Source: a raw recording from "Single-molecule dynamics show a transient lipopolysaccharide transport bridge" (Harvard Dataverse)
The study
The authors label one subunit at a time (LptA, B, C, D or E) of the machinery that carries LPS from the inner to the outer membrane, and film single molecules in bacteria (inferred to be live Escherichia coli) by TIRF, which lights only the cell side next to the coverslip.

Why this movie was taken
It is one of several repeats comparing labelled LptB with and without arabinose-induced extra wild-type LptC. This is an uninduced control: no arabinose, no stimulus during filming. Yellow to white: LptB, the cytoplasmic ATPase of the inner-membrane complex (tag and dye unknown). Blue: cell bodies from one inverted phase-contrast still taken about 26 s earlier and repeated in every frame; it cannot show change and may be offset. 150 frames, 0.10 s apart, 0 to 15.2 s, the start of a 51 s recording. Single panel: a spot-rich 30.7 µm crop, 0.080 µm per pixel, lightly smoothed, background subtracted, fixed contrast, no bleach or drift correction. Spots may vanish by bleaching, blinking or leaving the lit zone; some may be dye on the glass. Brightness and spot counts cannot be compared between movies.

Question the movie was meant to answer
How do single LptB molecules behave over time in cells without induced extra LptC, as a baseline for induced cells?

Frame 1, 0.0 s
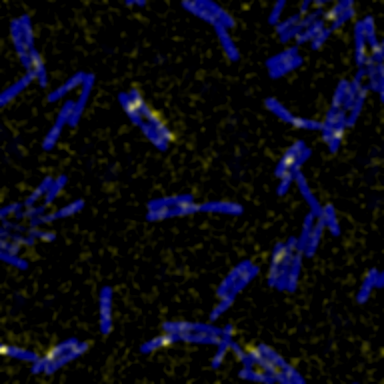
LptB is the ATPase at the cytoplasmic base of the lipopolysaccharide (LPS) transporter. From other work, two LptB subunits sit beneath the membrane proteins LptF and LptG and use ATP to pull LPS out of the inner membrane. LptC, anchored beside them, passes it to LptA, whose periplasmic bridge leads to LptD and LptE in the outer membrane [PMC9972910]. A continuous flow of LPS could thus keep the outer leaflet sealed as the cell grows. A bridge joined at both ends should restrain LptB, because outer-membrane proteins tend to stay in small patches; FepA, for example, keeps within about 0.18 µm radius [PMC5147803]. An unbridged complex should wander farther in the inner membrane, although some inner-membrane proteins that reach into the periplasm, such as TonB, are confined too (about 0.27 µm) [PMC5147803]. Unassembled LptB would probably move through the cytoplasm too fast to give a sharp spot in a 0.1 s exposure. LptB motion and persistence therefore bear on assembly, and these cells, without induced extra LptC, set the baseline.

At the start, detectable LptB is sparse: most rods show no distinct bright focus, while a few carry one or several, including a side-by-side pair with foci near one end and along one flank. The compact foci fit slow or held LptB, though one frame cannot establish mobility. Flank foci may be membrane-associated, but the earlier cell still may be offset, and some could be dye on glass. Dark cells need not lack LptB, since labelling may be partial and TIRF reaches only the glass-facing side.

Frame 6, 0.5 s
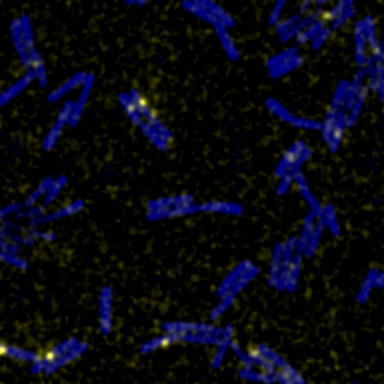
LptB already seems to fall into more than one kind of behaviour. Several foci hold their place for half a second, including one near the end of a cell in the lower cluster and one on a short neighbouring rod, each shifting by about 0.1 µm or less. From other work, a freely diffusing inner-membrane complex would typically move a few tenths of a micrometre in that time, so these molecules are probably restrained, as a bridge to the outer membrane would do. Dye stuck to the glass would also stay still, and half a second is short.

Other LptB signals are less steady. In the side-by-side pair, the foci at one end and along the flank rearrange from frame to frame, while the far-end focus fades. These could be mobile, unbridged complexes, but crowding prevents me from linking identities, and blinking could mimic movement. A focus in the right-hand cluster fades after about 0.2 s; bleaching, blinking or departure from the lit zone would look alike, so its loss does not show disassembly.

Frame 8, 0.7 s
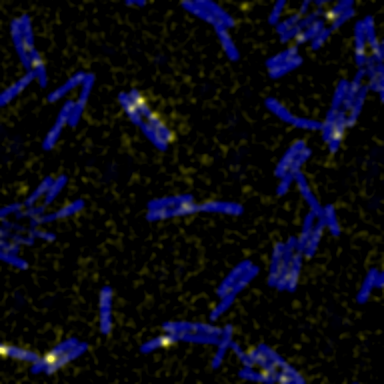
LptB continues to show both steady and short-lived behaviour. The focus on a slanting rod below the central cells stays within about 0.1 µm, and the focus at the lower end of the right-hand chain of cells barely moves, as expected if bridges to the outer membrane restrain these complexes. In the side-by-side pair, the two end foci and the flank focus also persist, so the rearrangement I described earlier now looks more like flicker around fairly fixed positions.

The far-end focus of that pair, which had faded, brightens again in nearly the same place. Its earlier fading was therefore probably a blink or a brief excursion out of the lit zone, or another molecule has arrived; permanent bleaching of a lone dye would not allow this.

Elsewhere, a focus on a short rod blurs and then disappears, and one at a cell end in the lower right cluster does the same, while foci appear farther along that cluster. Faster, unbridged LptB could do this, but these molecules cannot be linked between frames.

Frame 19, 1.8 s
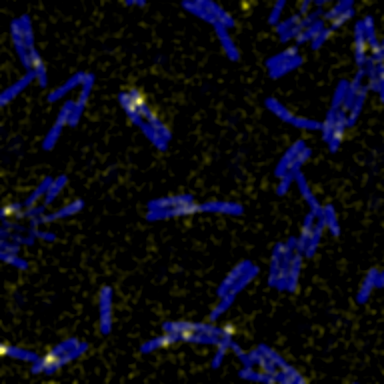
LptB's steady population now holds for longer. The foci on the slanting rod and at the lower end of the right-hand chain stay within roughly 0.1–0.2 µm for another second, and so does the pair's flank focus nearest mid-cell. Freely diffusing complexes would probably have strayed farther, so restraint is plausible, whether by a bridge to the outer membrane or by some other confinement. On the short rod to the left of the slanting one, LptB is looser: it wanders back and forth over about 0.3 µm.

In the side-by-side pair, the far-end LptB creeps some 0.5–0.6 µm inward along the cell between about 1.0 and 1.7 s and is gone at 1.8 s. This fits a slow, unbridged complex that then bleached, blinked or left the lit zone. A second flank focus appears beside the held one from 0.8 to 1.3 s, about 0.9 µm away, so this flank carries at least two LptB molecules and the apparent shift there is not one molecule's path.

In the lower right cluster, LptB creeps about 0.9 µm by 1.6 s, as mobile complexes might. Other LptB foci appear late, on the rod beside the slanting one, at its far junction and in the left cluster, either arriving or recovering from dark states. A spot outside any outlined cell also brightens, a reminder that dye on glass can mimic held LptB.

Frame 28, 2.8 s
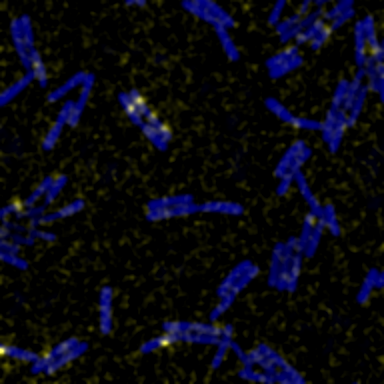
One held LptB molecule may now come loose. At the lower end of the right-hand chain, LptB that had kept its place since the start moves about 0.8 µm along the rods in small successive steps between 2.4 and 2.8 s, dimming as it goes. Release from a bridge to the outer membrane would do this, though escape from another kind of confinement would look the same. The focus on the slanting rod, in contrast, still stays within about 0.1 µm. On the short rod to its left, LptB drifts about 0.3 µm and drops to a faint signal at 2.8 s, which one frame cannot tell from a blink.

LptB in the left cluster shifts and dims by 2.1 s, disappears, and reappears at 2.8 s about 0.9 µm from its earlier place; either one mobile complex or two molecules could do this. Another focus, in the rods below the right-hand group, creeps roughly 0.5–0.8 µm between 2.4 and 2.8 s after wandering nearby since about 1.1 s, plausible for an unbridged complex in the inner membrane.

In the side-by-side pair, LptB shows again near the far end at 2.8 s, but about 0.9 µm inward from the original end site and 0.4 µm from where the earlier focus was lost. It may be that molecule recovering from a dark state or another LptB. The flank focus nearest mid-cell has not moved.

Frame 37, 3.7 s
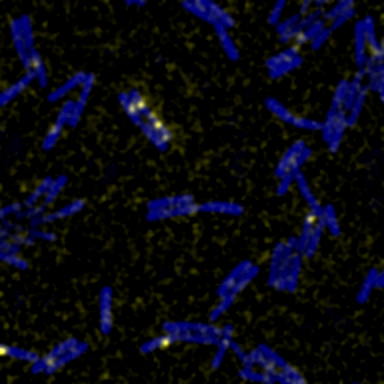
LptB now gives a candidate for capture, as well as new mobile signals. In the central right-hand chain, the LptB that crept upward until 2.8 s reaches the chain's upper end by about 3.0 s and then stays within about 0.1 µm to 3.7 s. An unbridged complex joining a bridge to the outer membrane would do this; one track with dim frames cannot exclude a second molecule. The focus on the slanting rod and the dimmer one at the upper-left cell junction also hold. LptB on a short rod beside the pair emerges at 3.0 s and hardly moves through 3.7 s, by arrival or by leaving a dark state.

On the short rod left of the slanting one, LptB recovers at 2.9 s, so its dimming was only a blink; it then creeps about 0.5 µm by 3.3 s and fades. This molecule therefore looks slowly mobile, as an unbridged or loosely confined complex might. LptB in the left cluster brightens at 2.9 s and is lost by 3.3 s.

In the side-by-side pair, a bright LptB leaves the far end and travels inward about 0.6–0.7 µm between 2.9 and 3.7 s, remaining visible, while the mid-cell flank focus stays put beside it. A third focus lights near the far end at 3.7 s. At least three emitters thus share this region, one of them plainly mobile.

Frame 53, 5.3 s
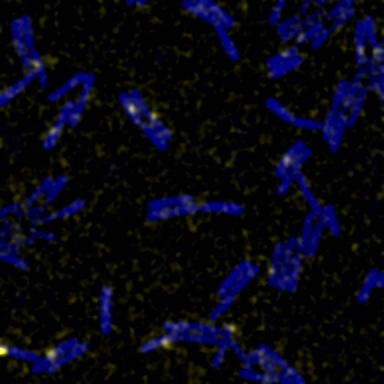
In the side-by-side pair, a mobile LptB runs up to one that is already held. The traveller moves on inward from 3.7 s and by about 4.0 s merges with the mid-cell flank focus, which has kept the same site since the start. The shared focus brightens briefly at 4.4 s, then one focus of ordinary brightness stays within about 0.1 µm through 5.3 s. Because the held LptB was there first, this is not evidence of capture; the traveller may have bleached, gone dark or left. The third LptB, near the far end, drifts inward about 0.9 µm from 3.8 to 4.6 s and is then lost. The neighbouring cell's end focus stays within about 0.1 µm, whereas the other end focus shifts about 0.3 µm and is gone by about 4.0 s.

The slanting-rod LptB remains fixed, extending its restrained run to over five seconds. In the central right-hand chain, LptB that had stayed within about 0.1 µm since 3.0 s dims after 4.5 s and is gone by 4.8 s without drifting, so bleaching or blinking is likelier than gradual escape.

On the short rod left of the slanting one, LptB lights again at 4.4 s after about a second of darkness and moves roughly 0.6 µm in successive frames by 4.8 s, consistent with a mobile complex.

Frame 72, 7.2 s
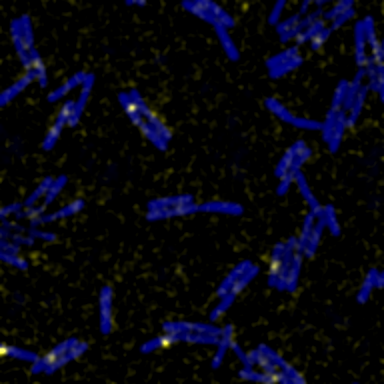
Held LptB continues to outlast its neighbours, and one more held molecule seems to come loose. The slanting-rod focus stays within about 0.1 µm, now for more than seven seconds. The end focus in the neighbouring cell of the pair, the pair's mid-cell flank focus and the LptB on the short rod beside the pair are also steady through 7.2 s, with dimmer spells that do not change their places. Bridges to the outer membrane would allow this, as would other confinement.

At the junction beyond the slanting rod, LptB holds within about 0.2 µm from 5.2 to 6.6 s, then moves about 0.7 µm along the rod in consecutive frames, stays bright to 7.0 s and disappears by 7.2 s. Release from a bridge is a plausible reading, and the continuous path makes two alternating molecules less likely. On the short rod left of the slanting one, LptB remains visible but wanders over about 0.4–0.5 µm, looser than the held foci.

In the rods below the right-hand group, LptB appears diffuse around 5.9–6.3 s, then sharpens about 0.5 µm away and stays there through 7.2 s: slowing on capture, or a second molecule.

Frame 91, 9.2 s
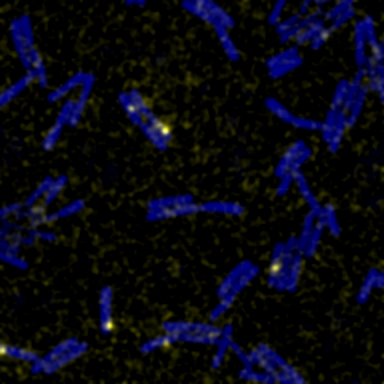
In the pair, one long-held LptB is lost and other molecules light up farther along. The mid-cell flank focus, which had kept its site since the start, is last bright at 8.1 s and gone by about 8.4 s with no drift, so bleaching or blinking is likely. Before it goes, a separate LptB is already visible at 8.1–8.2 s, roughly 1.1 µm toward the far end, and wanders a few tenths of a micrometre. A brighter one appears beside it by 8.8 s, about 0.7 µm away, and alone dominates by 9.2 s. The overlaps show at least three molecules in succession, with no need for one complex to jump between bridges.

The end focus in the neighbouring cell and that on the slanting rod keep their places. LptB on the short rod beside the pair also holds, then goes dark at 9.2 s. LptB in the right-hand chain fades around 8.2–8.6 s and recovers in place, as a held but flickering emitter would.

On the short rod left of the slanting one, LptB peaks near 7.5 s, dims from 7.9 s and is lost by 8.4 s after shifting about 0.3–0.4 µm. In the rods beyond the slanting one, LptB wanders over about 0.6 µm between 7.5 and 9.1 s, probably unbridged. LptB newly appears at the end of the isolated upright rod by 9.2 s, by arrival or recovery from a dark state.

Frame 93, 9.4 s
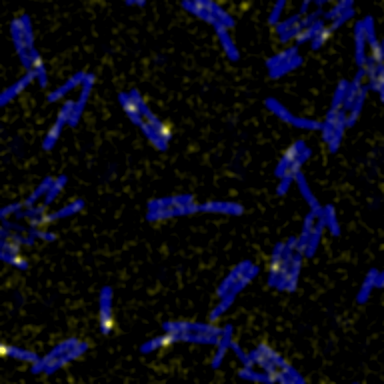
LptB's held population shows little net movement over these 0.2 s, while LptB lights up or comes to rest in one cell. At the lower rod end of the left cluster, no distinct LptB is visible at 9.2 s; a blurred signal appears at 9.3 s and sharpens within about 0.4 µm by 9.4 s. A mobile complex slowing as it joins a bridge would do this, but one blurred frame could equally be a dim, newly lit molecule that was already held. A faint signal lay near this same rod end between about 6 and 8 s, which favours a site occupied before.

On the isolated upright rod, LptB dims and shifts about 0.2 µm, then is bright again near its starting place. That looks like localisation noise or tethered wobble rather than escape. At its new flank site, the pair's LptB stays within about 0.1 µm. On the short rod beside the pair, the LptB that had held for six seconds is dark at 9.2–9.3 s, and a dim signal returns within about 0.3 µm at 9.4 s.

The slanting-rod LptB recovers brightness in place, so its dimming at 9.2 s was not loss. LptB at the upper-left junction likewise dims and brightens at the site it has kept throughout, as a held, flickering emitter would.

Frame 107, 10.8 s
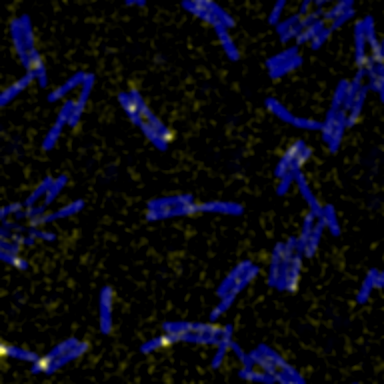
LptB on the pair's flank now looks mobile, with slower spells. It wanders within about 0.3–0.4 µm until 10.1 s, then moves about 0.8 µm to the cell end by 10.6 s, dim and at times smeared on the way but faintly visible. Motion during the exposure would smear a single complex like this, so one mobile LptB is likelier than a second lighting up, though the dim frames leave room for it. In the lower part of the right-hand chain, LptB fades on one side by 10.1 s as another appears about 2 µm away, apparently in a different rod, and holds there. Such alternation can mimic a jump.

On the short rod beside the pair, LptB comes back brighter and about 0.3–0.4 µm from its old site, moves a further 0.5–0.6 µm between 9.9 and 10.5 s and is lost by 10.7 s. That could be the held complex released, but the dark gap and higher brightness allow a different molecule.

The newly visible LptB in the left cluster stays within about 0.3–0.4 µm through 10.8 s, which supports restraint without showing capture. The slanting-rod LptB and the neighbouring cell's end focus also remain fixed. LptB on the isolated upright rod is gone by 9.6 s with no outward drift visible, so bleaching or blinking is likely. On the short rod left of the slanting one, LptB reappears at 10.3 s, nearly 1 µm from where it was last seen, and stays within about 0.4 µm.

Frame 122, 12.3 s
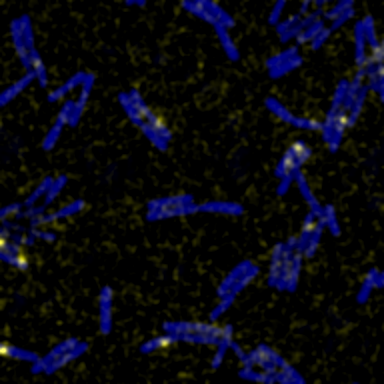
LptB on the pair's flank is clearly mobile. Its focus leaves the cell end after 11.0 s, moves back about 1.2 µm in half a second while remaining visible, then keeps wandering over about 0.5 µm to 12.3 s without settling. Its spread corresponds to roughly 0.2–0.3 µm²/s, comparable to unbridged inner-membrane proteins (about 0.13 for TatA and 0.4 for a single-helix protein [PMC4276291]), so this LptB is probably not tied to the outer membrane. At 12.1 s a second LptB lights up about 1.7 µm away along the pair, so two molecules are present again.

The neighbouring cell's end focus, fixed since the start, vanishes between one frame and the next at 11.9 s with no drift or dimming beforehand; single-step bleaching or a blink of one dye fits best. The slanting-rod LptB stays fixed. At the lower rod end of the left cluster, LptB makes an excursion of about 0.6 µm around 11.9 s and comes back, so it is loosely confined rather than fixed. The recent arrival on the short rod left of the slanting one fades by 11.3 s.

In the short cells atop the central right-hand chain, blurred LptB signal resolves into two foci by 12.3 s, through slowing or newly lit molecules. Farther down the chain, LptB appears at 11.6 s and shifts about 0.5 µm, while the focus lit at 10.1 s near its lower end holds within about 0.3 µm until 12.0 s and is lost.

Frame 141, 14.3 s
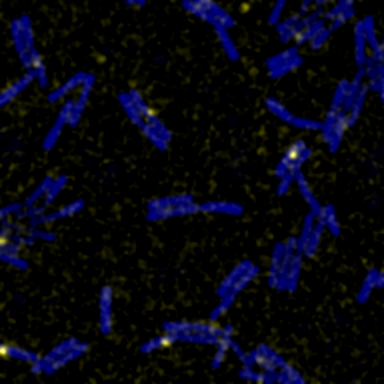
On the pair's flank, the travelling LptB meets a second molecule. It approaches the focus that lit up at 12.1 s, and the two stand about 0.7–0.8 µm apart from 12.6 to 12.9 s; by 13.1 s one focus remains between their positions. It then stays within about 0.3 µm to 14.3 s, and another focus flickers about 0.9 µm away near 13.5 s. One LptB may have bleached or both may lie too close to resolve, so this pause does not show capture of the traveller.

The slanting-rod and upper-left-junction LptB keep their sites through brightness flicker, as stable bridges to the outer membrane would allow. In the right-hand group, LptB first seen around 11.3 s holds within about 0.2 µm until 13.9 s, another restrained candidate. The left-cluster LptB shifts at most about 0.3 µm by 13.0 s and is gone by 13.3 s; bleaching, blinking or release could end it. Nearby, at the margin of the field, a very bright focus that appeared about 12.2 s persists.

Atop the central right-hand chain, LptB travels about 1 µm back along the cells between 13.1 and 14.3 s, visible in each frame, and ends as one bright focus: a mobile complex. In the lower right cluster, LptB wanders about 0.8 µm out by 13.2 s and part-way back, joined by a second focus from about 13.6 to 14.0 s. LptB flashes at the isolated rod's end at 12.6 s, too briefly to classify.

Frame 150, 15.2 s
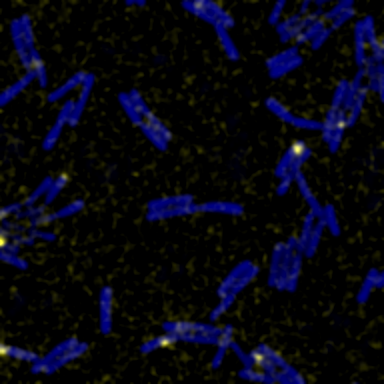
LptB atop the central right-hand chain reverses, then pauses. After its run back along the cells, its focus moves about 0.5–0.6 µm toward the cell end between 14.3 and 14.6 s, then stays within roughly 0.2–0.3 µm to 15.2 s, dimming at 14.9 s and recovering in place. The back-and-forth path is what diffusion of an unbridged complex looks like. The pause could be capture by a bridge to the outer membrane, but it lasts only about 0.6 s, and this LptB has paused and moved on before.

The pair's flank LptB dims at 14.6 s and is gone by 14.7 s without visible drift, so bleaching or blinking is likelier than gradual release. In the right-hand group, the LptB that had held since about 11.3 s lies roughly 0.5 µm away by 14.6 s, after dim frames, through loosening or a second molecule. LptB in the lower right cluster sharpens by 14.7 s and stays within about 0.3 µm, by slowing or recovery from a dark state.

The slanting-rod LptB has now kept its site for essentially all 15 s, as has a very bright focus at the field margin in the lower-left rods, and the upper-left-junction LptB persists through flicker. The uninduced baseline is therefore mixed: some long-held LptB, plausibly bridged, alongside mobile and transient signals. Dye on glass may contribute, though few spots lie outside the cells and most of those are faint, so most bright foci are probably in or on bacteria.

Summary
LptB is the ATPase that drives LPS out of the inner membrane. From other work, LptC, LptA and LptD/E carry the LPS on, and a bridge joined at both ends should restrain LptB, whereas an unbridged complex should wander. Over 15 s, detectable LptB was sparse and mixed in behaviour. On the slanting rod, LptB kept its site within about 0.1 µm from 0.0 to 15.2 s, and the upper-left junction focus did so through flicker. Other LptB held for seconds: the end focus in the neighbouring cell of the side-by-side pair (0 to 11.8 s), the pair's mid-cell flank focus (0 to about 8.3 s) and the short rod beside the pair (3.0 to 9.1 s). Mobile LptB was visible too. On the pair's flank, one focus travelled about 1.2 µm past other molecules (2.8–4.0 s) and another ran back and forth between about 10 and 13 s. LptB on the short left rod wandered over several tenths of a micrometre with a dark gap. A few foci changed behaviour: the central chain's from creeping to held (about 3.0 s), the right-hand chain's and the junction's from held to moving (2.4–2.8 and 6.6–7.0 s). Many losses came without drift, fitting bleaching or blinking. The mix persisted throughout, with only a slight decline in visible foci.

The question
Partly. Without induced extra LptC, some LptB stays at one site for seconds, while other molecules move within the cell envelope. The slanting rod shows the held state best (0.0, 1.8, 7.2, 10.8 and 15.2 s); the pair's flank shows the mobile state best (2.9–3.9 and 10.8–12.6 s), spreading at roughly 0.2–0.3 µm²/s, similar to inner-membrane proteins in other work [PMC4276291]. Holding is consistent with bridging to the outer membrane but does not demonstrate it. Other confinement can also slow inner-membrane proteins, as for TonB [PMC5147803], and dye stuck to cells or glass stays still, although few spots lay outside the cells and most of those were faint. Bleaching and blinking obscure true residence times. This movie alone cannot give the bridged fraction or show what extra LptC does; that needs tracking across repeats and comparison with induced cells.

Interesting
1. Two held LptB foci began to move in small successive steps: the right-hand chain after about 2.4 s and the junction beyond the slanting rod after 6.6 s, each by about 0.7–0.8 µm. A bridge may have come apart. Confidence is moderate that they loosened, low that a bridge was involved. Two-colour imaging with labelled LptA or LptD would show whether the partner stays behind.

2. LptB in the central right-hand chain crept about 0.7 µm, then held within 0.1 µm from 3.0 to 4.5 s, possibly through capture by a bridge. Confidence is low to moderate, as dim frames leave room for a second molecule. Faster imaging, and LptA depletion, would test whether stopping needs a bridge.

3. On the pair's flank, apparent jumps near 4.0 and 8.6 s were separate LptB molecules overlapping in time, whereas the movement from 10.1 to 12.6 s looks like one traveller. I am fairly sure of the overlaps. Several LptB molecules in so small a region, some held and some mobile, would suit bridges that form and dissolve independently; sparser labelling and long-lived dyes would test this.

